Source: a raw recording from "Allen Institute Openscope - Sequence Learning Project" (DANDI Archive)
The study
Head-fixed mice on a running wheel passively watch three 2 s natural movie clips (A, B, C: greyscale close-up footage of mice and their surroundings) while four visual cortical areas are imaged at two depths each. Random-order sessions come before and after training sessions, in which A-B-C repeats for 50 minutes. The study asks whether cortical neurons come to predict a learned sequence, and whether this is common to several areas.

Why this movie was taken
It is one recording of many, not chosen for what it shows. It is from a training session with no earlier one on record, 45 min in (repeats 453-463 of 500). Awake female mouse 687158, 127 days old, Cux2-CreERT2;Camk2a-tTA;Ai93(TITL-GCaMP6f); running speed 0 throughout. Two-photon imaging of lateromedial visual cortex (LM), 273 µm deep; GCaMP6f in upper-layer excitatory neurons brightens when a cell fires. Left: fluorescence, fixed contrast. Right: the same field as dF/F against each pixel's median in this clip, 0% (black) to +94% (white); flickering speckle is noise. Pixels 1.19 µm; 142 frames over 59.32 s, about 0.42 s apart, each averaging 4 raw frames, smoothed. Clips run back to back: A at -1.2 s, B 0.8, C 2.8, A 4.8, and so on every 2 s. There is no grey screen.

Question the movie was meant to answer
Which cells change in brightness, when, and does their activity bear any relation to the clips?

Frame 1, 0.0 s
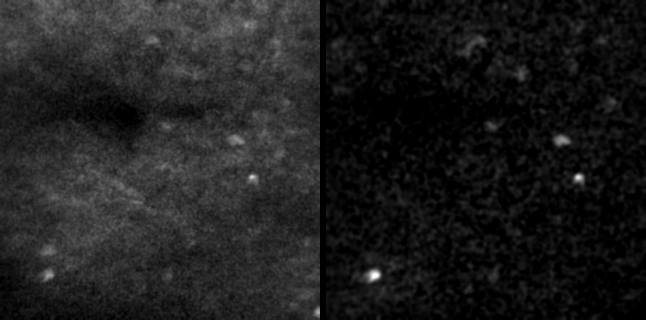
This is a sparse-firing patch of lateromedial visual cortex, a higher visual area that receives much of its input from V1. The labelled Cux2-lineage neurons are upper-layer excitatory cells that excite one another and are held in check by inhibitory neurons, unlabelled here. When one spikes, calcium enters through voltage-gated channels and GCaMP6f brightens, then fades over several hundred milliseconds, so each flash reports recent firing, blurred in time. After about 450 repeats of A-B-C, the question is whether particular cells fire at a fixed point in each 6 s cycle, as visual drive or learned prediction would require, or independently of the clips.

At this moment, 1.2 s into clip A, only a few cells are active. One soma in the lower left is strongest, with two more on the right side, below the vessel's level; a few weaker cells and a curved patch near the top, possibly a process or cell rim, rise slightly above their medians. The lower-left cell's neighbour is bright in fluorescence but barely in dF/F, so it is near its usual level. Most of the tissue is diffuse neuropil with fine neurites, and the dark band is probably a blood vessel or its shadow. One frame cannot link any cell to clip A; that needs recurrence at about 6 s intervals.

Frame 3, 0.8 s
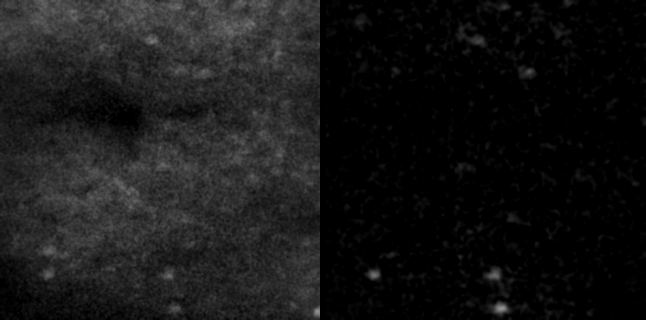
Activity passes from one small group of neurons to another during the last 0.8 s of clip A. The two right-side cells lose most of their signal within 0.4 s and reach background by 0.8 s, as expected of GCaMP6f when calcium is cleared and firing stops. The lower-left cell declines more slowly, probably because it began with more calcium or kept firing.

Meanwhile a top cell and one near the right edge peak at 0.4 s and fade, while a bottom-centre cell rises and stays partly raised. The cell just below it, faint at 0.4 s, is the brightest now. The top flash sits at one end of the earlier curved patch, so that patch probably included this soma.

These staggered onsets could be different neurons driven by successive moments of clip A, or spontaneous firing. Clip B is only now starting, and the lowest cell was already rising, so its onset is not a visual response to B; anticipation cannot be judged without repeats. The neuropil also dims slightly, suggesting lower shared input.

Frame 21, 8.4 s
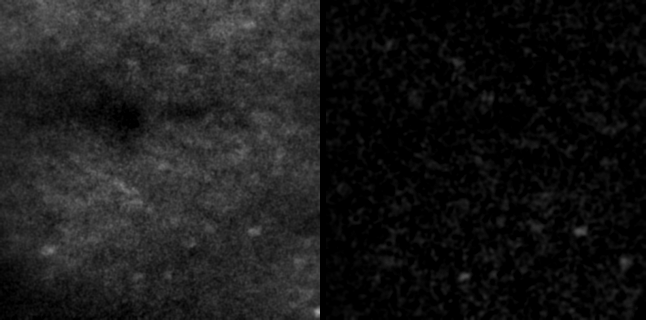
Firing stays sparse and keeps moving between neurons, and the first full cycle gives a mixed answer about locking to the clips. The lower-left soma, strongest 1.2 s into the first A, is at background 1.1 s into the next A (5.9 s), so it does not respond to A on every repeat. The bottom-centre cell also breaks the pattern: raised as A ended, it flashes more strongly late in C (4.6 s) and has faded by mid-A.

Its neighbour is a better candidate. It is modestly raised 0.9 s into the first B, then fires strongly 0.8 s into the second (7.6 s) and is still fading at 8.4 s. The lowest cell, bright at the first A-to-B switch, is faintly raised again early in the second B. Two matches among many cells could be chance.

A cell at the very left edge flashes early in C, with only a faint rise in the soma beside it, and an upper-right cell brightens from C into A; these need another cycle. Variable responses are common in upper layers, where changing inhibition and brain state can probably hold a driven cell below threshold.

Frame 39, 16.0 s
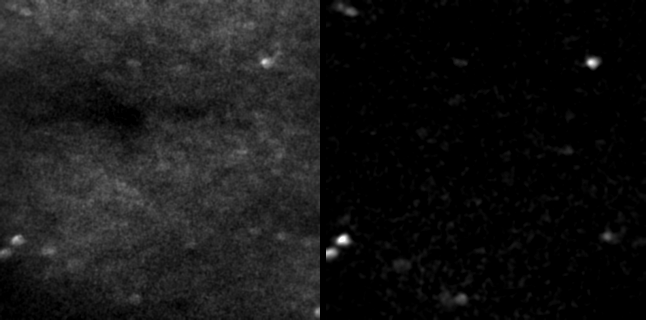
The sparse firing continues, and the best new candidate for a clip link is a left-edge neuron. It is bright 0.5-0.9 s into one C (9.3-9.7 s) and brighter still 0.3-0.8 s into the next (15.1-15.6 s), now beside a second active cell at the very edge. In the first C that very-edge cell was the bright one and this neuron rose only faintly, so two of three Cs are clear. It also fires 0.5 s into A (11.4 s), as strongly as in the first of these two Cs, so C is not its only trigger. It is already raised about 0.5 s before the later C begins; that could be anticipation or a late response to B.

Other cells are less consistent. The soma beside the persistently bright lower-left cell flashes at 9.7 s but not in the next C, and the upper-right cell does the reverse. A right-side cell fires hard around the C-to-A switch (10.9 s) and is still raised at 12.2 s, suggesting a burst or continued spiking.

The earlier B candidate is up again, peaking 1.1 s into B (13.9 s), a third B in a row at nearly the same point. Several other cells and the neuropil rise with it around 14 s, suggesting a moment of shared input.

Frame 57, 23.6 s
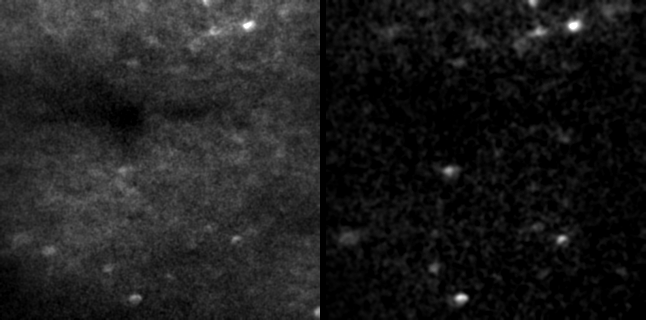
The left-edge neuron strengthens its link to clip C: silent 1.0 s into B, it is up 0.2 s into C, strongest at 0.6-1.5 s, then leaves only a diffuse trace in A. That is a third C in a row with clear firing. The early rise still cannot separate a quick visual response from anticipation or late-B drive. The upper-right cell, active in the previous C, skips this one.

A neuron above the vessel stays bright from early A to mid-B, then fades slowly through C. That outlasts GCaMP6f's decay after a brief burst, so it probably keeps spiking across the clip change. A low bottom-centre cell flashes late in C and persists into A, next to a weaker flash 1.9 s into C from the neuron that fired late in the first C. The B candidate fires 0.9 s into B, its fourth B in a row within a few tenths of a second of the same point.

Neuropil brightens broadly from late C, and by 0.8 s into A several new somata and a streak, probably a neurite, are lit near the top. This suggests increased shared input, perhaps an arousal shift; slight tissue movement could contribute. Neuropil also rose in the previous A, later and less strongly, so the size and onset of the response vary from repeat to repeat.

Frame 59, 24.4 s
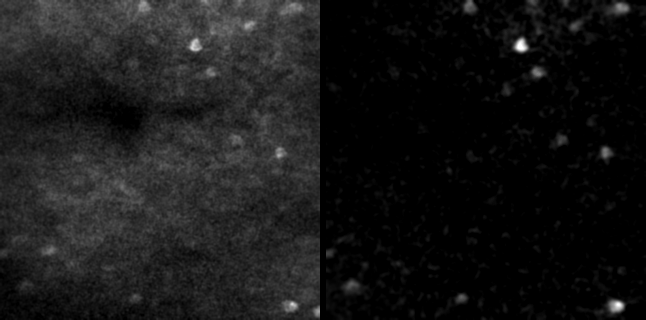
Activity sweeps through a new set of neurons in the second half of clip A while shared input falls. The top cell that was brightest at 0.8 s into A loses about half its signal within 0.4 s, just as a soma below it fires hard and two weaker neighbours rise. By 1.6 s that soma is still strong, probably because it keeps spiking or carries a large calcium load. A right-side cell above mid-field peaks and fades as another nearer the edge rises, and a cell near the bottom-right corner comes on strongly. These brief, staggered responses would fit successive moments of A driving different cells, but one pass cannot show that.

A weak soma low on the left also rises; it lies about 30 µm from the one active 1.2 s into the first A, which stays at its usual level. The C-linked left-edge neuron has faded.

Neuropil drops clearly by 1.6 s, so its rise did not outlast the clip. It also fell late in the first A and in the A just before this one, which hints at clip locking. The vessel stays in place, arguing against sideways movement.

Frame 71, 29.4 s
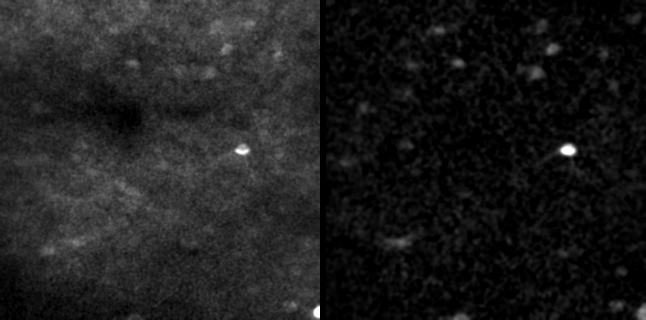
Sparse firing continues across B, C and into the next A, with sustained bursts alongside brief flashes. A neuron at the extreme bottom-right corner bursts 1.3 s into B, more than doubles its fluorescence and, with renewed peaks in C, stays bright into A, over 3 s, so it probably keeps spiking. Fine streaks fanning from it at onset are probably dendrites filling with calcium. It had brightened slightly 1.0-1.4 s into the previous B. Its neighbour, bright late in A, had faded by early B.

Two adjoining cells above the vessel, strongest in the second half of B, stay partly raised through C into A, so they mark no single clip.

An upper-right neuron, next to but distinct from the one that skipped the last C, bursts 1.7 s into B and is fading by 0.5 s into C, so C did not start it. At the left edge, the very-edge cell is raised early in C while the C-linked soma beside it stays quiet, a missed repeat for that link.

A right-side cell, weakly raised late in C, now fires intensely 0.6 s into A, with faint processes visible. It last fired 1.5 s into an earlier B (14.3 s); this and its early rise make a purely A-driven response unlikely.

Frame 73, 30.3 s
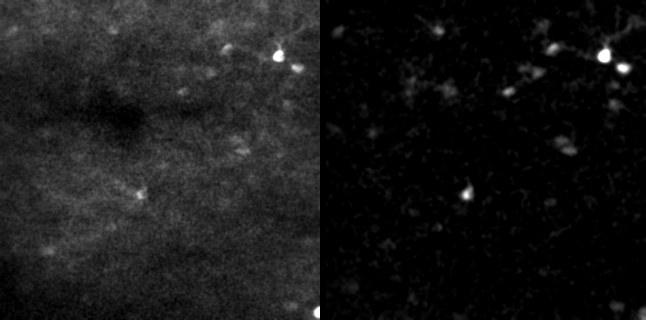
Activity passes to new neurons through the second half of clip A. The right-side cell dims within 0.4 s and has lost most of its signal by 0.8 s, so its intense firing was probably a short burst. An adjoining soma is up by 1.1 s into A, and both then fade. A top cell with a faint process also peaks at 1.1 s.

By 1.5 s, an upper-right neuron and its close neighbour fire strongly after being near background one frame earlier. The brighter one is the neuron that burst late in the previous B. Thin processes from its soma are probably dendrites filling with calcium as action potentials spread back into them. A mid-field cell below the vessel switches on too. Their near-joint onset could reflect a shared moment of clip A or common cortical input; the frame interval cannot resolve which fired first.

Meanwhile diffuse neuropil dims, as it did late in the first and previous As. That strengthens the hint of clip-locked population input, though individual neurons remain far less consistent.

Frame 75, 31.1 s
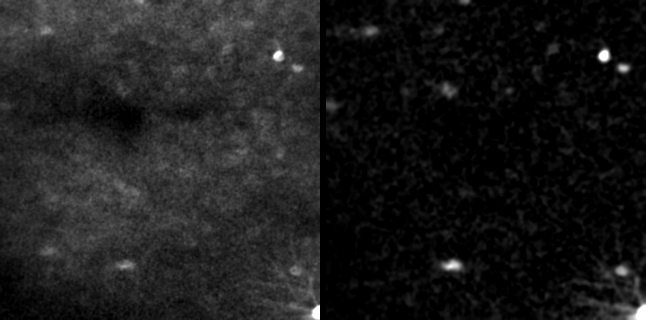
Firing shifts from the upper-right and mid-field neurons to cells along the bottom as clip A gives way to B. The extreme bottom-right neuron rises at 30.7 s, just before B, then fires hard 0.3 s into B, with several dendrites lit well away from the soma. This suggests a strong burst, with action potentials probably spreading back into the dendrites, though synaptic input could add to the calcium. It also burst in the previous B, but its activity then lasted into A and its new rise starts before B, so B's onset alone cannot explain it. A smaller soma beside it follows.

A bottom-centre cell, not one of those active around the first A-to-B switches, also starts just before B and strengthens after it. Anticipation, late-A drive or chance all remain possible.

The brighter upper-right soma persists while its processes fade, as expected if thin dendrites clear calcium faster. The mid-field cell is nearly silent within 0.8 s, indicating a brief burst.

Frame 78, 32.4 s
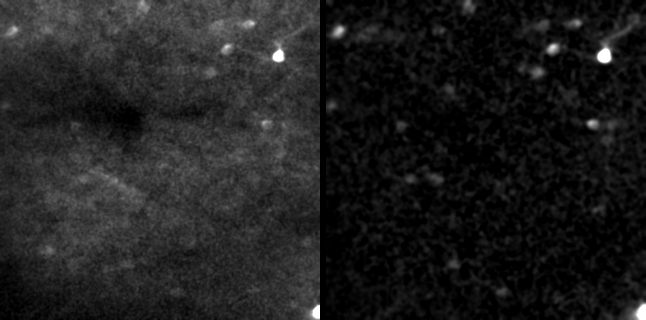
Activity moves through clip B into an upper-right group. The bright upper-right soma, carried over from A, dips 0.8 s into B, then rebounds. By 1.6 s a process leading from it toward the tissue edge is lit, so it has probably fired a second burst, with calcium entering a dendrite. Its close companion fades instead, so the two do not stay coupled despite their near-joint onset in A.

A cell nearer the top peaks 0.8 s into B, and one beside the bright soma at 1.2 s; both then decline. A right-side cell and one in the upper-left corner come on late in B. These staggered peaks could follow moments of the clip, but need recurrence.

The bottom-centre cell is almost silent by 1.6 s. This fits a brief burst around the A-to-B switch. The bottom-right neuron's dendrites dim while its soma stays bright, as expected if thin dendrites clear calcium faster, though the saturated soma hides any partial decline.

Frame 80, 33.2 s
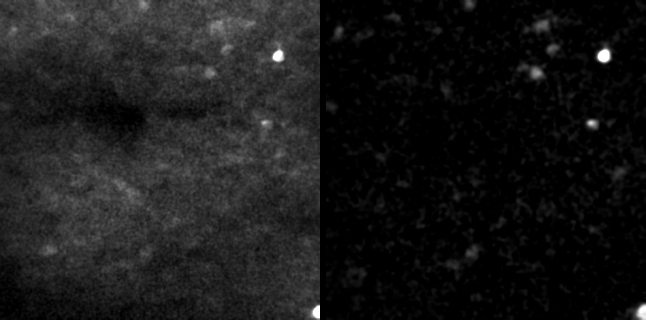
Activity crosses the B-to-C switch without a shared response from the visible cells. One neuron below mid-field flashes in the frame at C onset and is near background 0.4 s later. That fits one or a few spikes and rapid calcium clearance. With frame averaging and smoothing, its spikes could be late-B, anticipatory or a quick response to C.

The right-side cell was already raised in B, peaks at the switch and then declines, so C did not start it. A cell left of the bright upper-right soma also carries over from B and strengthens slightly into C, while the upper-left cell and the upper-right group's earlier B-active neurons fade. The bright soma loses its lit process but stays saturated, which suggests that the second burst's dendritic calcium is clearing faster than the somatic calcium.

Left-edge activity is only faint 0.4 s into C. The C-linked neuron was up by 0.2 s in an earlier C, so this repeat gives no early support for its link; later C still matters.

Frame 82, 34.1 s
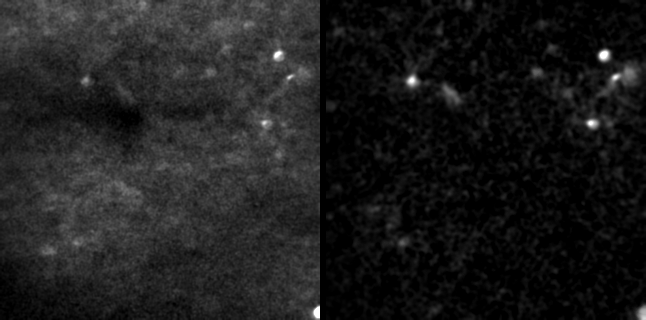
Clip C recruits a new upper-left neuron, while the candidate C-linked neuron at the left edge fails to respond. A soma above the vessel, silent 0.4 s into C, is up by 0.9 s and brighter at 1.3 s, with faint processes fanning from it. It probably fires several spikes, sending calcium into nearby dendrites. An elongated patch beside it follows the same time course and could be a tilted cell or thick dendrite.

By 1.3 s, a compact spot with a tapering tail lights up below the bright upper-right soma, next to a larger, diffuse cell. These could be a dendrite and its out-of-focus soma, or two neurons. Neuropil also rises slightly; a small focus shift may contribute.

The right-side cell, which I described as declining, brightens again, suggesting renewed firing. The left edge stays faint at times when it was bright in earlier Cs, so that link is unreliable: drive from C may be gated by state, or the earlier matches were partly chance.

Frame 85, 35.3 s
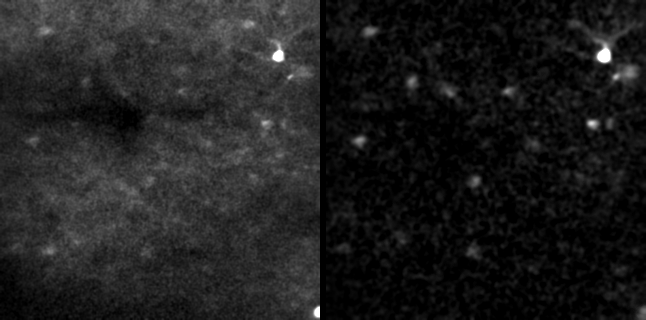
The bright upper-right neuron fires a renewed, strong burst 0.5 s into clip A. Branching dendrites fan from its enlarged soma, one frame after they were dark, probably as back-propagating action potentials open calcium channels along them. In the previous A it switched on about 1 s later in the clip, and it also burst during B, so it is not tied to one moment of A; intrinsic or state-driven bursting may contribute.

A soma below the vessel flashes late in C, 1.7 s in, and fades over 0.8 s, consistent with a brief burst; a cell near the top does the same more weakly. The upper-left neuron also decays gradually into A. The compact spot, its tail and the diffuse neighbour brighten and dim together, which favours, without proving, a dendrite and out-of-focus soma of one neuron.

Around the C-to-A switch, several weaker cells rise, including one on the left that strengthens into A. Without recurrence, these could be spontaneous.

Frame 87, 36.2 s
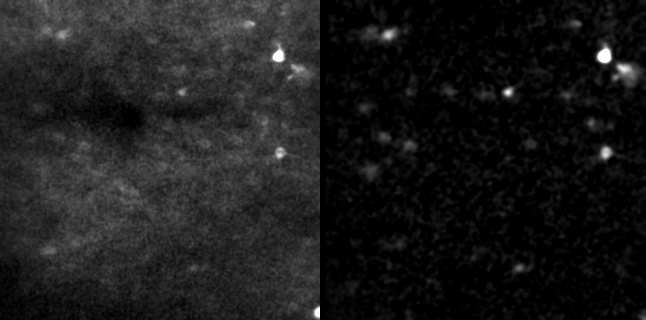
The second half of clip A again recruits different neurons in turn. On the left, a soma active 0.5 s into A fades as its neighbour flashes at 1.0 s; that neighbour has lost most of its signal by 1.4 s, consistent with one or a few spikes. By then, a right-side soma and one near the top are up strongly, while a cell just above the vessel has built up more gradually, probably through continued spiking. This last cell also rose 1.1-1.5 s into the two previous As, more weakly, so it is a candidate for drive by the second half of A; the others have had only one pass.

The bright upper-right neuron keeps its dendrites lit until 1.0 s and loses them by 1.4 s, with its soma still saturated, so its burst has probably eased. Its close companion, which fired 1.5 s into the previous A, now fires at 1.4 s, a second match at nearly the same moment. The diffuse body beside them holds its level while the compact spot dims, which leaves open whether those two belong to one neuron.

Neuropil dims slightly again late in A, adding modest support for clip-locked population input, although tiny focus changes could contribute.

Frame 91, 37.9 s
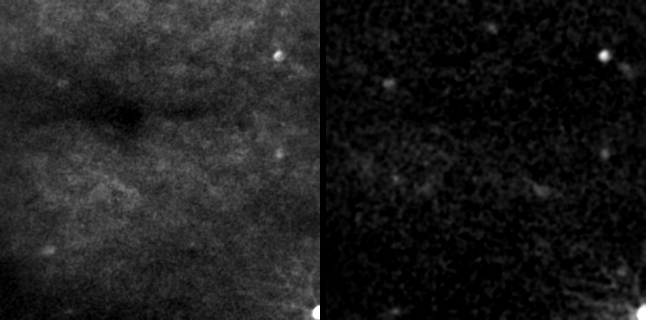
Most active neurons fall quiet across the A-to-B switch, then the extreme bottom-right neuron bursts. Its soma is near its median late in A, rises slightly 0.6 s into B, and by 1.1 s is intense, with dendrites fanning far into the tissue. This is probably calcium entering as action potentials spread back. It has now burst during three successive Bs, making it the best recent B candidate. However, its onset has moved from just before B to over half a second into it, and the bursts lasted different times, so this looks more like loose drive or intrinsic bursting than precise timing.

The bright upper-right soma finally declines from saturation, its diffuse neighbour fading with it. The right-side soma peaks 1.8 s into A and decays over about 1.2 s, consistent with firing that has stopped or slowed. A top cell flashes 0.2 s into B and is almost gone one frame later; a lower-right soma lasts two frames. Lower neuropil brightens mildly mid-B, perhaps from increased shared input.

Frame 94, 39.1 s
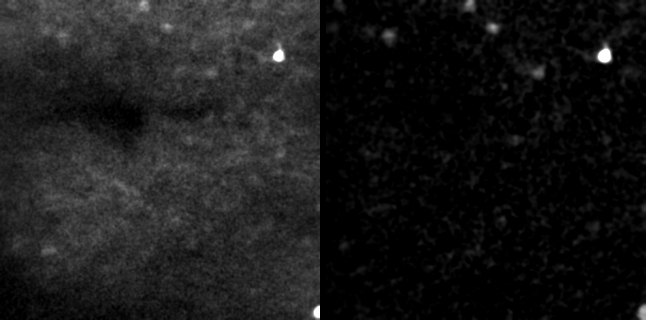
The bright upper-right neuron bursts again late in clip B, giving its best timing match so far. Its soma dips 1.1 s into B, saturates by 1.5 s and then lights a short process that stays lit into C, probably a proximal dendrite filling with calcium. In the previous B it also dipped, then rebounded with a lit process by 1.6 s, and in the B before that it switched on 1.7 s in. Because it also bursts at varying moments in A, this could still be coincidental intrinsic rhythm.

The bottom-right neuron's dendrites fade within 0.8 s and its soma has clearly declined by C, so this burst was shorter than the earlier one that lasted into A. Upper-left cells flash late in B; they are not the corner cell active late in the previous B, and one of them also fired in the A just before.

By 0.3 s into C, two top cells and one above the vessel's level come on from near background. Quick visual drive is possible, but the last C onset showed no such group. The left edge remains quiet, and neuropil loses its mid-B rise.

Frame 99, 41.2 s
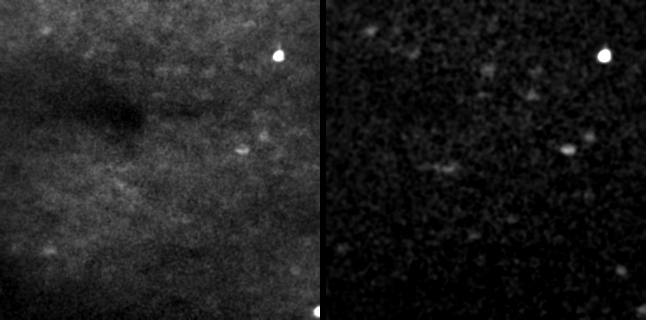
Clip C recruits a compact group of neurons above the vessel, and activity passes to others as A begins. The cell already rising at 0.3 s peaks 0.7 s into C, while three neighbours rise then and peak at 1.2 s before weakening. Their overlap could reflect a shared moment of C or mutual excitation; recurrence is needed.

On the left, a neuron flashes at 0.7 s and persists at 1.2 s, but it lies well apart from the C-linked pair at the left edge. Both of that pair stay at background throughout, so the left-edge neuron has now missed three Cs in a row after three clear responses. The bottom-centre neuron that fired late in the first C is just detectable 1.5 s into this one.

The bright upper-right soma relights a process toward the edge at 1.6 s, suggesting another burst. A right-side cell switches on around the C-to-A change and stays bright 0.4 s into A. It also came on around this switch two cycles ago, but others passed without it.

Neuropil brightens mildly as A starts, which would fit input rising early in A and dimming later.

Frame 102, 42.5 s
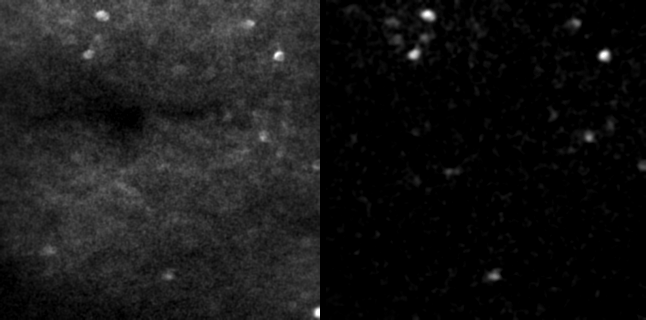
Clip A again passes activity through a succession of neurons before shared input falls. On the right, the cell that switched on around the C-to-A change weakens by 0.9 s into A as a neighbour peaks, then both decline. The same cell handed over to a neighbour in the A two cycles ago, but to a different one, so the order in which cells follow one another is not fixed.

Two top-left neurons come on together by 0.9 s and stay bright, probably through continued spiking, while a mid-field cell peaks then and a top-right one at 1.3 s. The bright upper-right soma loses its process and leaves saturation, so its burst has eased.

Neuropil drops sharply by 1.7 s, the largest such fall so far, strengthening the case for a late-A fall in population input, though a focus change could contribute. Against that fall, a bottom-centre neuron switches on just before B. It is the one raised late in the first A that also flashed late in early Cs; late-A drive and anticipation remain inseparable.

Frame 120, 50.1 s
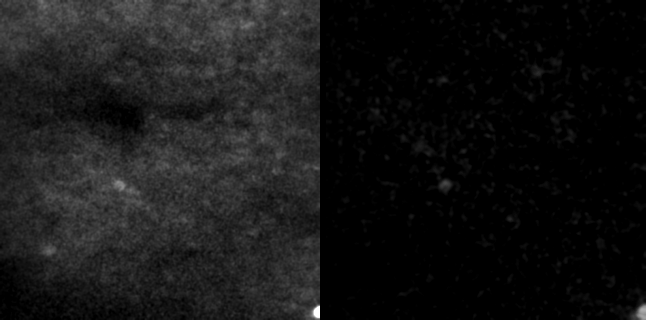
Sparse firing continues across more than a full cycle, but the bottom-right neuron keeps its link to clip B. It bursts about 1.3 s into this B (44.2 s), with faint dendrites lit, and again from about 0.7 s into the next (49.6-50.1 s), making five successive Bs with a burst. The bursts are smaller against a soma that has stayed about twice as bright since the first of them, so dF/F understates them. A further burst late in C that lasts into A (46.3-47.1 s) shows that B is not its only trigger. The bright upper-right neuron, by contrast, falls to near its median by 1.0 s into B and stays there, which favours intrinsic or state-driven bursting over a clip response.

A top-left cell stays active from A through B, dips, then strengthens in the second half of C and fades, so it probably fired again. The bottom-centre neuron has gone by mid-B but flashes 1.8 s into C (46.7 s), the point at which it fired in the first C. Other cells mid-field take brief turns.

Neuropil rises from late C, is broadly up 0.7 s into A, and falls by the A-to-B switch. That again supports a recurring population rhythm.

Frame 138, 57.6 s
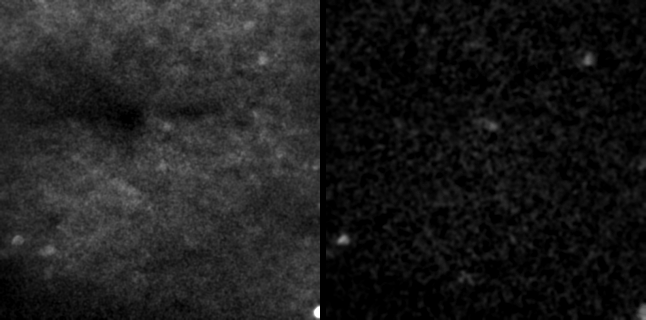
Several neurons now fire again at the clip moments they favoured before. A left-edge neuron, the earlier C-linked cell, is faintly raised at the start of one C and fires strongly 0.3 s into the next (57.2 s), with nothing between, so that link is unreliable rather than spurious.

A bottom-centre neuron, faintly raised early in C, fires intensely 1.7 s into it, the same moment as its flashes in the first and previous Cs. It decays into A, then fires a second burst 1.4 s into A (54.3 s) that fades into early B, so late A also drives it at times. Its left neighbour fires 1.0-1.1 s into B (56.0 s), the point at which it fired in the first four Bs, after a long gap. A lower-left cell rises with it.

The bottom-right neuron bursts 0.7-1.1 s into this B too, with several dendrites lit (56.0 s), a sixth successive B. Its loose preference for B holds.

Neuropil breaks its pattern here: it is lowest early in C and 1.0 s into A, rebounds late in A, and climbs again from mid-B into C. Its late-A fall is therefore a tendency, not a rule.

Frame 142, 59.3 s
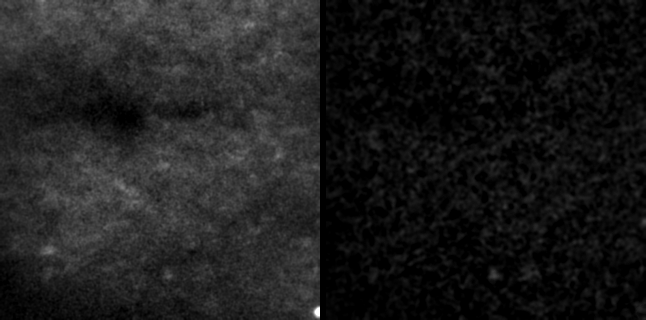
Brief firing passes between neurons through the rest of clip C, then almost stops as A begins. The left-edge neuron fades over about 0.8 s, as expected once firing stops. A mid-field cell lights for one frame, then a bottom-centre neuron flashes 1.5-1.7 s into C alongside a weaker lower-left cell. That neuron has now been raised 1.5-1.9 s into six of the ten Cs, its best-supported timing. Its signal is mostly gone 0.1 s into A, with a faint trace remaining at 0.5 s.

The bottom-right neuron returns to its median by A, though its fluorescence remains about twice its level in the first 25 s. Neuropil was already high by mid-C and stays high into early A, so this repeat shows no separate rise with A.

Overall, most activity is sparse and variable, but a few neurons return to the same clip moment on about half the repeats, more often than randomly shifted cycles would give. Visual drive gated by changing excitability is the simplest explanation. No cell shows clear prediction, which this fixed-order clip cannot separate from visual response.

